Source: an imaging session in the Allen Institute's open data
# One picture in eight puts the inhibitory cells of visual cortex into a different state

A mouse ran on a disc and watched eight photographs, each flashed over and over for a while. In a small patch of its primary visual cortex, one photograph stood apart. When it came up during running, more than half of the inhibitory neurons climbed over a few seconds to about twice their usual calcium signal and stayed there, even in the grey gaps between flashes. A smaller, deeper group fell to its baseline.

Yet once it was repeating, this picture produced the weakest flash response of the eight. One possible reading is that the other seven drive one set of inhibitory cells, which holds down another set. This picture does not, and so running or arousal is free to push the second set up. The same hour also revealed a dozen scattered cells that share a slow signal of their own, and a response to picture changes that kept its full size after the mouse had given up reporting them.

## The circuit and the experiment

Cortical inhibitory neurons fall into a few families. Parvalbumin (PV) cells inhibit the bodies of excitatory neurons, and somatostatin (SST) cells inhibit their dendrites. Cells containing vasoactive intestinal peptide (VIP) are concentrated in the upper layers and mainly inhibit SST cells, which inhibit them in return. Other families populate layer 1. Earlier work shows that VIP cells favour faint stimuli and SST cells strong ones (Millman et al., 2020), and that the effect of running on each family depends on what is on the screen (Pakan et al., 2016; Dipoppa et al., 2018).

In this five-month-old male, the calcium indicator jGCaMP8s was targeted to inhibitory neurons of all families. Nothing in the recording says which cell belongs to which, so every family name applied below is a guess. A two-photon microscope sampled eight planes, 400 µm wide and 44 to 318 µm deep, about 11 times a second. The account rests on 415 cell bodies, leaving out possible duplicates between planes and cells near the edges, some of which drifted out of view. Activity is given as ΔF/F, the percentage by which a cell's fluorescence exceeds its baseline.

The mouse was at the stage of training where photographs replace gratings. A picture appeared for a quarter of a second every three-quarters of a second, and a lick just after it changed earned water. I call the pictures A to H, and a run of one picture a block. The mouse reported 91 of 105 changes in the first 27 minutes, while licking at 10% of repeats. After minute 34 it reported only 10 of 117, though it still licked at times and went on running in bouts. Its cortex can therefore be compared at work and idle at much the same running speed.

## One picture splits the population

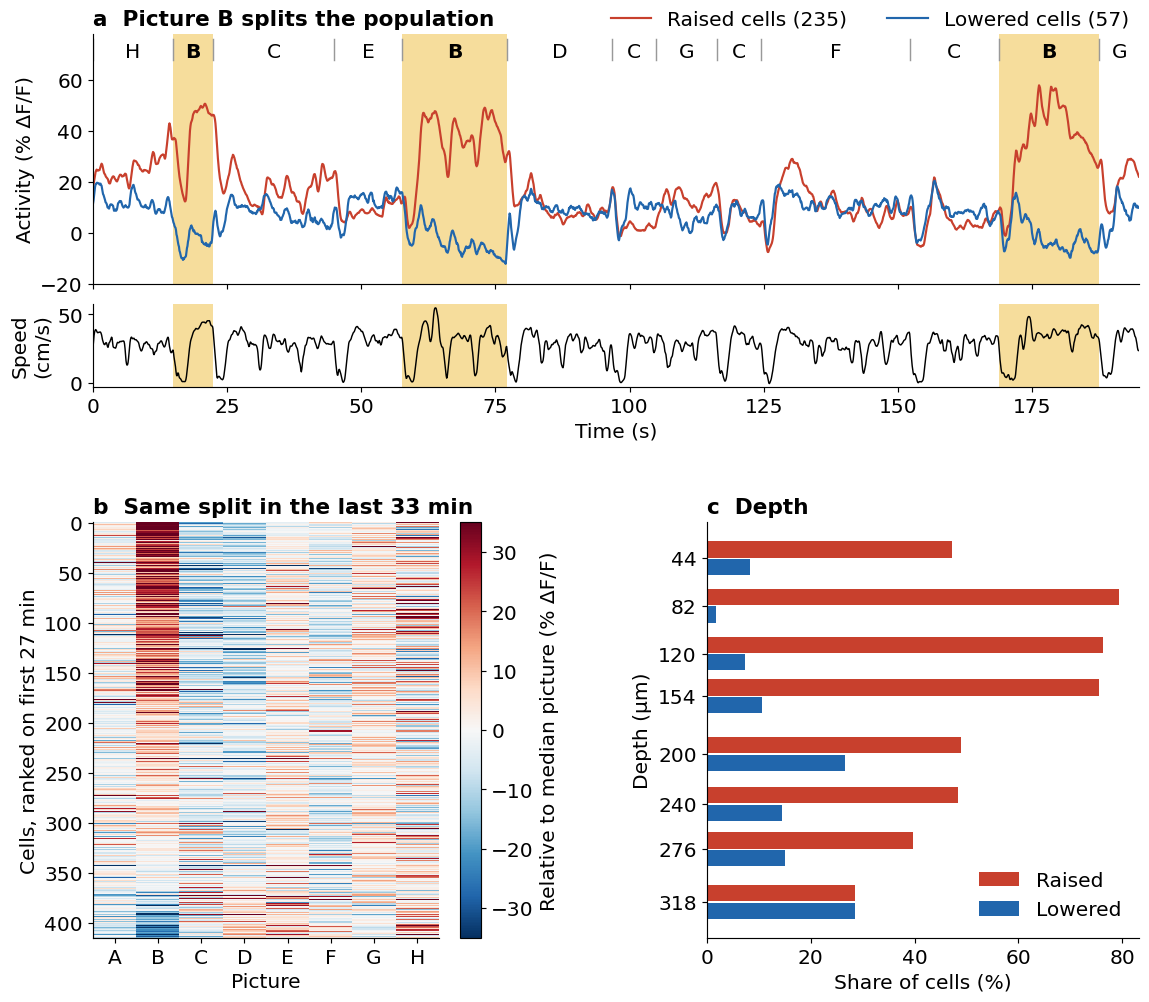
During running, picture B (number 62 in the Allen Institute's set) raised the activity of 235 cells, or 57%, from an average of 22% ΔF/F with the other pictures to 49%. It lowered 57 cells, or 14%, from 17% to 2%. I call these two ends of a continuum the raised and the lowered cells. Panel a follows both groups through three minutes of the task; the dips they share are pauses to drink. Every picture shifted many cells, but none as far: the whole population averaged 34% with B and between 15% and 23% with each of the others. In all, 221 cells were most active with B, where an even share would be 52.

The split was stable. Cells ranked in the first 27 minutes fell into much the same order afterwards (panel b), and the size of each cell's effect correlated at 0.85 between the working and idle periods.

The two groups lay at different depths (panel c). Between 82 and 154 µm, in upper layer 2/3, 77% of cells were raised and 6% lowered. At 318 µm the two kinds were about equally common, at roughly 30% each.

Movement does not explain the split. The mouse ran at 35 cm/s with B and 34 cm/s with the other pictures, and the cell counts already allow for speed and for time in the session. A general rise in arousal fits poorly, because 48 of the 57 lowered cells were excited by running and so should have gone up. Nor is the effect a glow from surrounding tissue. The raised cells brightened more than four times as much as their surroundings, and about two-thirds of the lowered cells dimmed in raw fluorescence while their surroundings brightened.

## The rise is slow and leans on running

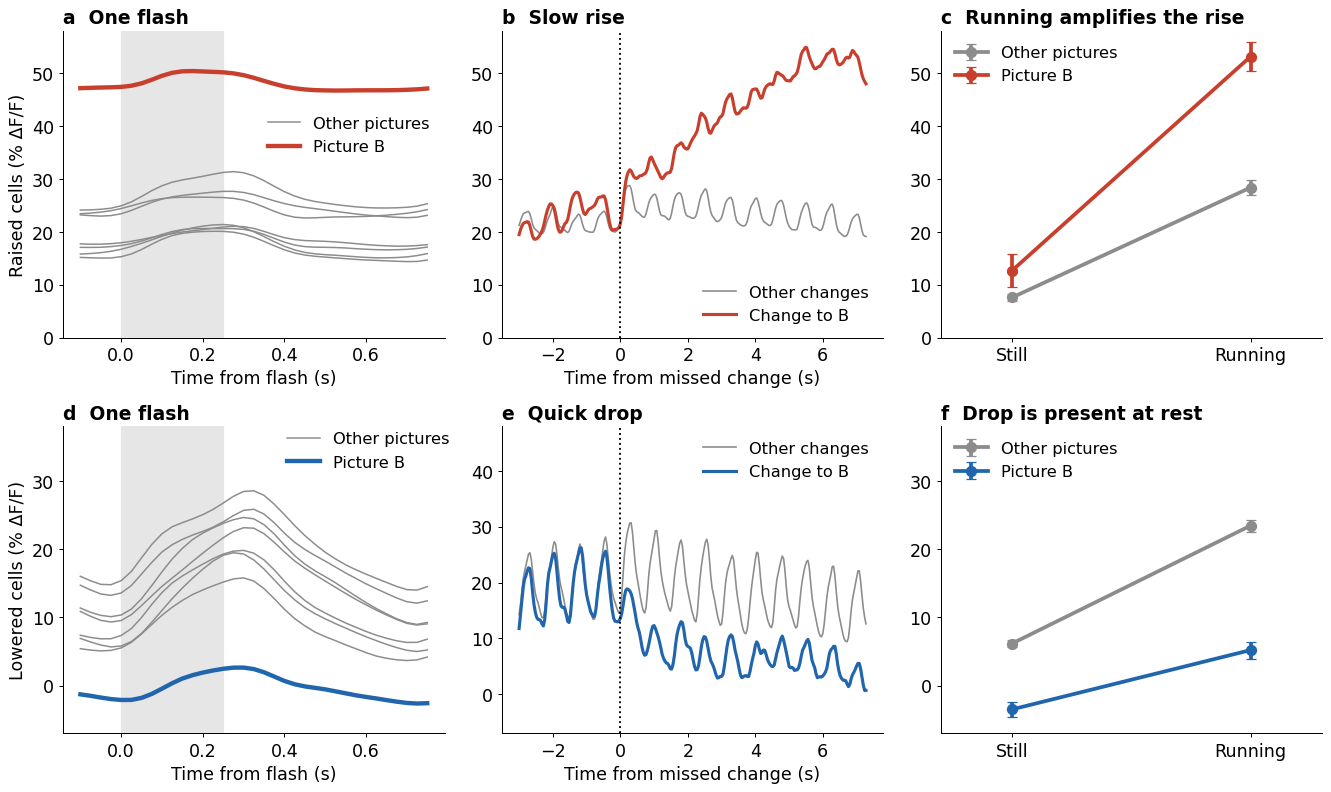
Once B was repeating, the raised cells added only about 3% ΔF/F at each flash, on top of a plateau that lasted through the gaps (panel a). The lowered cells were strongly visual, adding 11% at each flash of the other pictures but only 4% for B (panel d). Across the population, repeats of B evoked the smallest flash response, 3.5% against 5.6%, and only 18 cells gave their largest flash response to them.

The first flash of B was not weak. The population answered it as strongly as other new pictures, 10% against 9%, but the balance shifted. The raised cells gave 12% against their usual 7.5%, and the lowered cells 6% against 15%.

The lowered cells settled sooner. Over all 33 scored changes to B, they made 59% of their eventual drop within the first flash cycle, while the raised cells made 8% of their rise. The raised cells took about five seconds to level off, even when the mouse missed the change and did not stop to drink (panels b and e). Part of this slowness is calcium accumulating: their estimated firing made about a third of its rise on the first flash and was complete by the fifth. The plateau could then last for more than half a minute.

Running and picture B reinforced each other (panel c). With the mouse still, the raised cells sat at 13% for B and 8% for other pictures, a difference too small to be sure of from only seven still blocks of B. With the mouse running in the same part of the session, they sat at 53% and 28%. The picture's effect grew from 5 points to 25. The lowered cells, in contrast, dropped clearly in both states, by 10 points at rest and 18 during running (panel f).

## The state may be a release from inhibition

Picture B may offer little contrast in the part of the visual field that this patch of cortex sees. The lowered cells, deeper and flash-driven like SST cells, would then lose their input at once. The raised cells, shallower and running-driven like VIP cells, would lose the inhibition those cells supplied, and their strong first response suggests that B also excites them. Release from inhibition matters most when there is excitation waiting, which would explain why running enlarges the rise. This matches the families' known contrast preferences. The photographs were not available, so B's low contrast is only a prediction.

If weak drive is the cause, an empty screen should act like B. When the flashes ended, the raised cells climbed from 2% to 57% in about three seconds while the mouse stood still. During the 11 seconds of running that followed, they sat at 63% and the lowered cells at 1%. Cell by cell, this pattern correlated at 0.70 with the effect of B, and with no other picture's effect above about 0.1. The rise therefore does not require running, though on this one occasion the sudden end of the flashes may itself have aroused the mouse.

Four things count against the simplest version of the story. First, the blank period before the task gave only half of the result. The lowered cells were quiet, but the raised cells stayed at 11% although the mouse was running, and the correlation with B was just 0.27. Their rise may need recent stimulation, or a kind of arousal absent at the start. Second, among the other seven pictures a weaker flash response did not bring a higher plateau. Third, the two groups are not a permanent seesaw: within a given picture their fluctuations were positively correlated, at 0.35. Fourth, 57% of inhibitory cells is too many to be VIP cells alone. Other families must join in, perhaps released by the same SST cells.

B was certainly visible to the animal, which caught 11 of 13 changes to it while working. The state is probably local, and a patch of cortex looking at another part of the screen might single out another picture.

## Running lifts most cells, and drinking lowers them

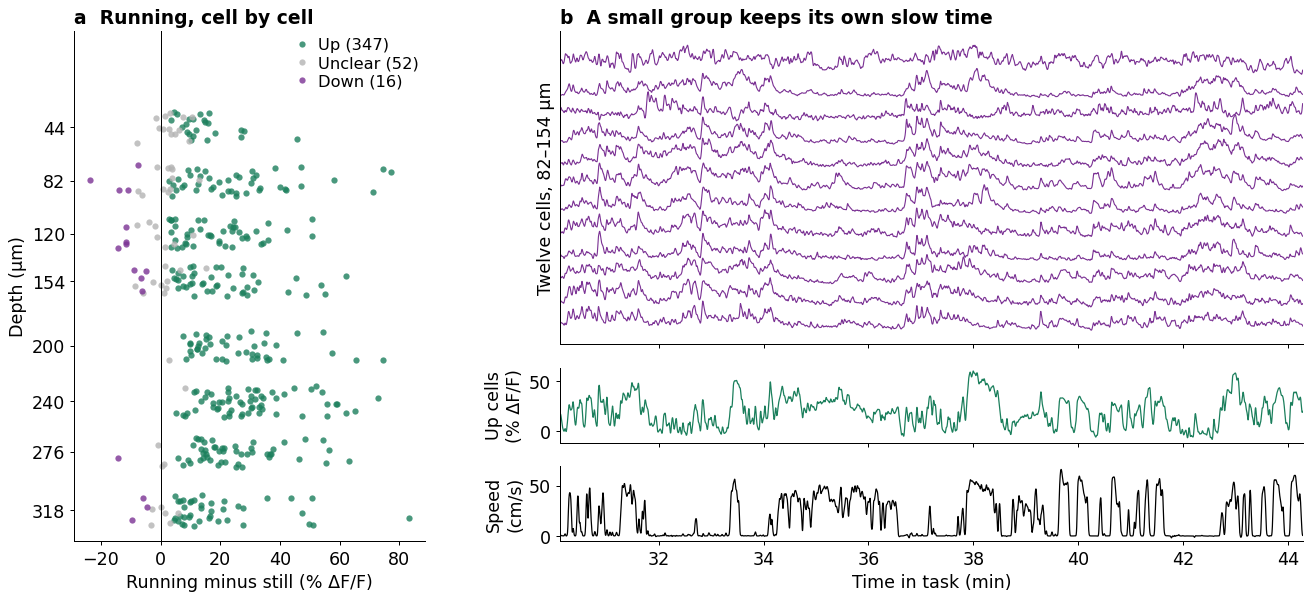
In the last 33 minutes, when the mouse alternated between running and rest, running raised 347 cells (84%) and lowered 16 (4%), picture for picture (panel a). Mean activity went from 7% to 28%. Between 200 and 276 µm the effect was almost universal, reaching 154 of 160 cells.

The cells anticipated the disc. Across 55 starts from rest, the population began to rise about half a second before running began and had completed more than half of its rise by then. The first part of the signal therefore cannot be feedback from running itself. It probably reflects arousal or preparation to move, for which acetylcholine is a plausible carrier, though small postural movements could contribute.

When the mouse stopped to drink, 361 cells fell and only 7 rose. Other work finds that reward excites most VIP cells across the cortex (Szadai et al., 2022), but no such widespread excitation showed here. Stopping explains only part of the fall. Within two seconds of a rewarded stop the population dropped by about 12 points, and its estimated firing by two-thirds. Equally abrupt stops without water lowered much the same cells, but by only 5.5 points in that time, with firing down by a fifth. The 12 such stops made while working cost just 1.5 points. Drinking seems to withdraw the cells' drive faster than stopping does, whether through the water or through the sustained licking.

## A dozen cells share a slow signal

Twelve of the 16 cells lowered by running lay between 82 and 154 µm, and most of them rose and fell together in episodes lasting up to a minute or two (panel b). The episodes were plain in raw fluorescence, although the small drop with running often was not. The cells were not neighbours: the typical pair was 150 to 200 µm apart, like any two cells at those depths. About ten more cells there followed the same pattern without being clearly lowered by running.

Their unity is more than a shared dislike of running. They were picked out in the later part of the session, yet they were already coupled in the first 27 minutes, when the mouse hardly rested. With the effects of speed and picture removed, the typical pair then correlated at 0.55, against 0.19 for other cells at those depths. Later in the session their joint activity took about 21 seconds to lose its resemblance to itself, against 7 seconds for their neighbours, although the two had been similar earlier.

These cells are not simply rest cells either. They gave a burst as running began and sank only as it continued. A slow shift of focus is an unlikely cause, since it should dim some cells as it brightens others, and no comparably strong mirror-image group appeared.

My guess is that they form one molecular subtype, tied together by a shared neuromodulatory input or by electrical coupling. Fine subtypes are known to differ in their dependence on brain state, and one superficial VIP type is more active at rest than during running (Bugeon et al., 2022). Pupil size, which might have identified the signal, was not available.

## Few cells are suppressed by the flashes

During running, a repeated flash excited 340 cells (82%), with the population beginning to rise within about 50 ms. The response grew with depth, from 3% ΔF/F in the top three planes to 7% at 200 µm and below, closer to the input arriving from layer 4.

Only 28 cells (7%) dipped at the flash. That number is generous, since just a handful dipped before light from the surrounding tissue was subtracted. A larger set of 86 cells climbed during the gap before the next flash, about half of them in raw fluorescence too. They made up a third of the two shallowest planes, and 61 were among the cells raised by B, where chance would give 49.

VIP cells are known to ramp up between familiar pictures in this task (Garrett et al., 2020). The ramp and the plateau may be one process on two time scales. The cells would begin to escape from inhibition in every gap, be checked by the next strong picture, and keep climbing when the picture is too weak to check them.

## The change signal outlasts the will to answer

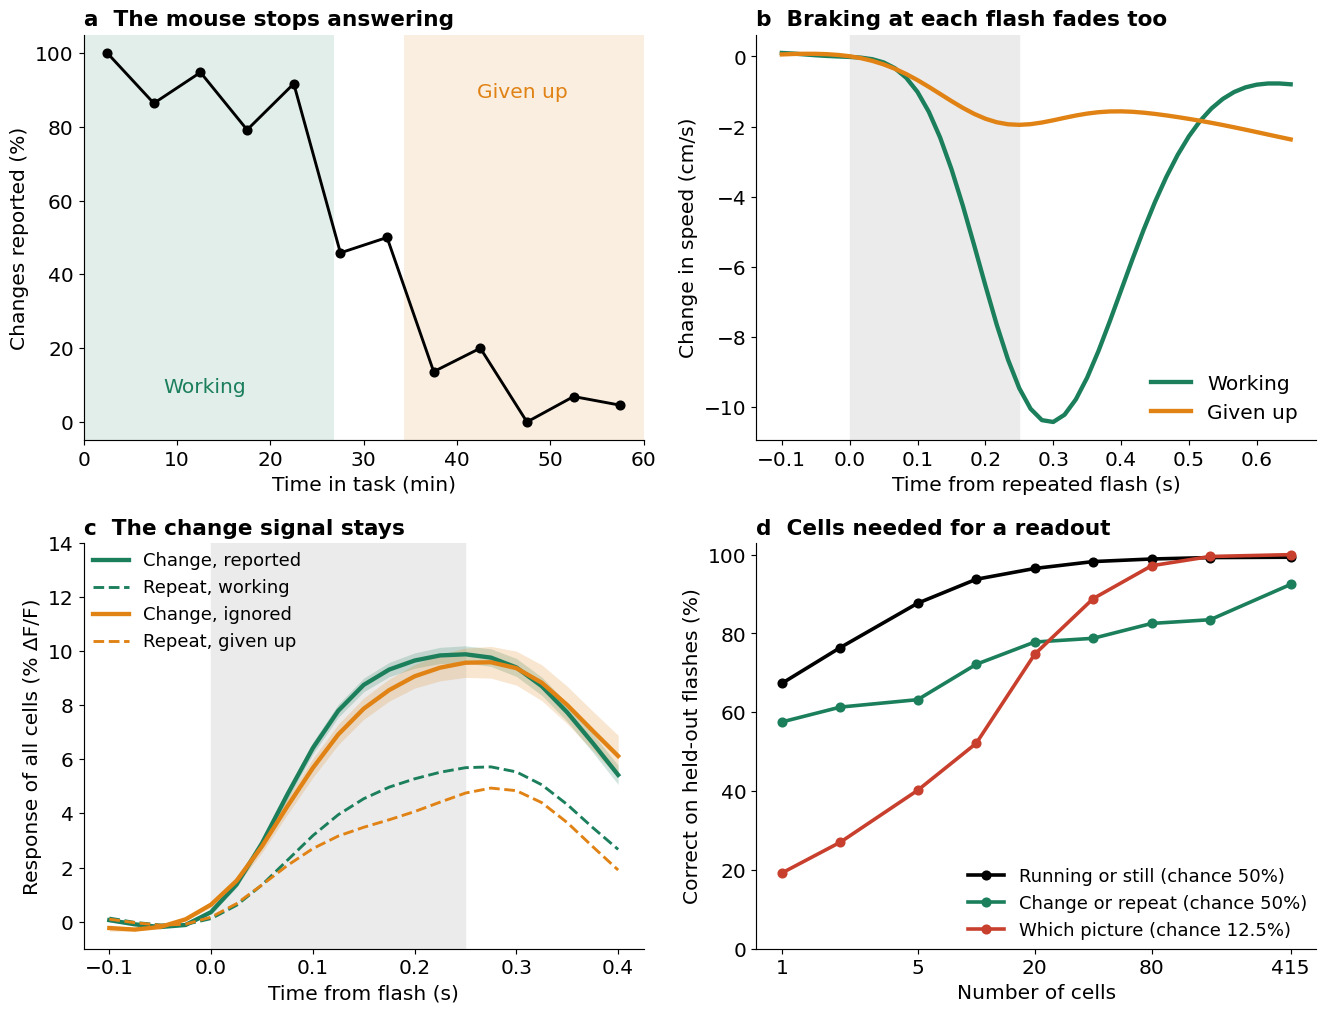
While the mouse was working (panel a), its feet treated repeated flashes as possible changes. Even when it did not lick, it slowed by about 10 cm/s from 37 cm/s, reaching its lowest speed 0.3 seconds after the flash (panel b). Braking ranged from 4 to 14 cm/s among the pictures and tracked how often each drew a false lick (correlation 0.90 over the eight). It looks like the opening move of a response that is then cancelled. Once the mouse gave up, braking at repeats shrank to 2 cm/s.

The inhibitory cells showed no such loss (panel c). In the first quarter of a second, well before the typical lick at 0.43 seconds, a reported change evoked 8.8% ΔF/F against 4.7% for repeats of the same pictures. In all, 240 cells responded more to the change and four responded less. On 40 changes that the idle mouse ignored while running at a similar speed, the figures were 8.2% and 3.8%. The extra response was thus 4.1 points when the mouse answered and 4.4 when it did not, a difference well inside the uncertainty of about 0.9. Hits came mostly early and misses late, but 17 earlier misses gave a similar 4.3 points. The extra response survived on ignored changes with little or no braking, and it shrank to between 2 and 3 points when the mouse stood still.

The early change signal here depends on the stimulus and on running, with no detectable dependence on the decision. Its probable source is adaptation: inputs used by the repeated picture weaken, and a new picture arrives through fresh ones. Whatever failed when the mouse gave up probably lay beyond these cells.

One blind spot points the same way. While working, the mouse caught only 4 of 13 changes to picture G, against 87 of 92 changes to the others. Yet the cells' flash response correctly identified G on eight of those nine misses.

## A few dozen cells identify a repeating picture

Although running moves most of these cells together, they differ enough to carry a precise record of the screen (panel d). From activity at the fifth or a later flash, in blocks it had not been trained on, a linear readout named the picture 52% of the time with 10 randomly chosen cells, 75% with 20, 89% with 40 and 97% with 80. Chance is 12.5%. All 415 cells together made virtually no errors. Much of this record is built up over earlier flashes. From the rise at one flash alone, 40 cells scored only 36% and the whole population about 80%.

A readout trained while the mouse worked was still about 99% correct after it gave up. Running mattered more than diligence: 40 cells scored 87% during running and 73% at rest. The selectivity probably comes from each inhibitory cell drawing on its own sample of excitatory inputs.

Running itself was cheaper to read, with five cells telling it from rest 88% of the time and ten cells 94%. Change was dearer. During running, twenty cells told a change from the preceding repeat 78% of the time, and the whole population reached 92%.

In this one patch of one mouse, then, the inhibitory population was governed mainly by what was on the screen and whether the animal was running, resting or drinking. Picture and running combined most strikingly for the picture whose repeats evoked the least. Whether that left the excitatory neurons more inhibited or less is open, because they were not recorded and many of the raised cells may spend their output on other inhibitory cells.

